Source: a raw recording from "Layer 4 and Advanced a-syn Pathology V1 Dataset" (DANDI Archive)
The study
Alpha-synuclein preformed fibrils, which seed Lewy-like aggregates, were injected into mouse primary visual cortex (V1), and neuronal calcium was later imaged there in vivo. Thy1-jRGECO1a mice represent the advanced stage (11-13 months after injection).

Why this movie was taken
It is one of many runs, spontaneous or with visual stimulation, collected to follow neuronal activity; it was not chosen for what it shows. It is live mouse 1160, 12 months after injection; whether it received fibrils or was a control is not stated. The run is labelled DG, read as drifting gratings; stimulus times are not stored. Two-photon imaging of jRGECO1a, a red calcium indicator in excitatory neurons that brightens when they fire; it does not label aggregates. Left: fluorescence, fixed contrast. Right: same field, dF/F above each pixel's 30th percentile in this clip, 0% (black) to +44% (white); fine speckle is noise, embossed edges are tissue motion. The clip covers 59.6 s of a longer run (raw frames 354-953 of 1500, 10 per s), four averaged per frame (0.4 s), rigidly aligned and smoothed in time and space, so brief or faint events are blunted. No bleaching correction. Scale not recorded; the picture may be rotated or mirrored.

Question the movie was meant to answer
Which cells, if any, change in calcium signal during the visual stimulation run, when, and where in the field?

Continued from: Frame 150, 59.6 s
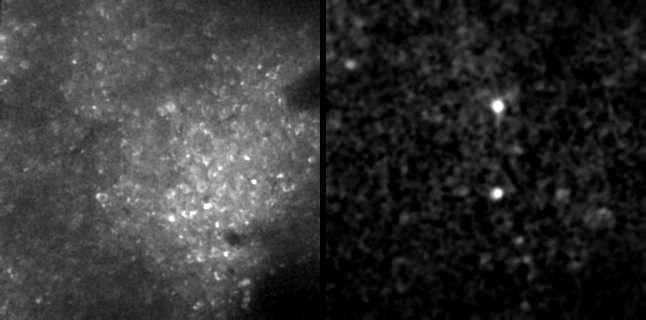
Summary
Excitatory V1 neurons fired sparsely and in turn throughout the clip, often as small groups. Spikes admit calcium faster than it can be cleared, so jRGECO1a brightens within one or two frames. It then typically fades within about a second, although sustained firing lasted longer. A few cells were already active at 0.0 s, and brief responses moved among others until 6.4 s. A neuron among the bright lower bodies reached the top of the scale by 10.0 s, cleared by 12.8 s and fired again at 17.6-18.0 s. In between, a scattered set responded at 14.8-15.2 s and an upper-middle neuron fired from 16.4 s. A ring-shaped cell beside the large vessel responded at 22.0 s, a central cell fired vigorously at 28.4-29.2 s, and a group below the dark hollow probably fired together at 36.0-36.4 s. The upper-middle neuron fired again at 34.8 and 40.4-40.8 s. Further central cells took turns at 43.6-50.0 s, and a wider set brightened at 56.8-57.2 s. Two neurons were still strongly raised at 59.6 s. Movement blurred the tissue mainly around 21 and 36 s. The field-wide dips came without blur and probably reflect quiet neuropil.

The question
The movie shows which cells change and when. Most secure responses lie in the densely labelled patch: the lower cell at 10.0-11.6 and 18.0 s, the upper-middle cell at 16.4-18.0, 34.8 and 40.4-40.8 s, the right-hand cell at 18.0 and 41.2-42.0 s, the central cell at 28.4-29.2 and 48.0-48.4 s, its lower-right neighbour at 3.6, 25.2 and 49.6 s, and two cells at 59.2-59.6 s. Sparse tissue also responded, notably at 0.0, 3.6 and 14.8 s. The left-edge spots and many spots at 35.6 s are insecure, and field-wide dips may hide weak firing. Visual drive is suggested but not proven: the field's activity pattern tends to return at multiples of about 4 s here and in two other grating runs, but not in one spontaneous run from this mouse. Without stimulus times no cell's tuning can be given, and without the animal's treatment no effect of pathology can be judged.

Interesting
1. Combinations of neurons recur, not only single cells. The upper-middle, right-hand and upper cells and the one below the hollow rise together at 17.6-18.0 s and again at 50.4-50.8 s. The lower-left soma of the 43.6 s pair is also the cell that fires at 59.2-59.6 s. A preferred grating returning is the likeliest cause; a spontaneously recurring assembly is the alternative. I am fairly sure of the recurrence, less so of its cause. Aligning the full run to stimulus times and comparing it with grey-screen runs would test this.

2. Several of the brightest compact bodies show little calcium change and keep their contrast while the tissue around them fluctuates. They could be lysosomal indicator, which raises baseline and lowers dF/F (PMC4846379), or unhealthy, calcium-loaded cells. My confidence is low, because high baseline brightness alone also shrinks dF/F. Matching them afterwards to lysosomal, cell-death and phosphorylated alpha-synuclein staining, with control animals, would help.

3. The broad haze swings by about 16% in dense and sparse tissue alike, in proportion to local labelling, without changing sharpness. That argues against focus, image brightness or stray light and for neuropil activity. In other mice, V1 neuropil follows gratings more reliably than single cells (PMC5519560); arousal could also contribute. Stimulus times, pupil and running records, with a calcium-insensitive reference fluorophore, would separate these.

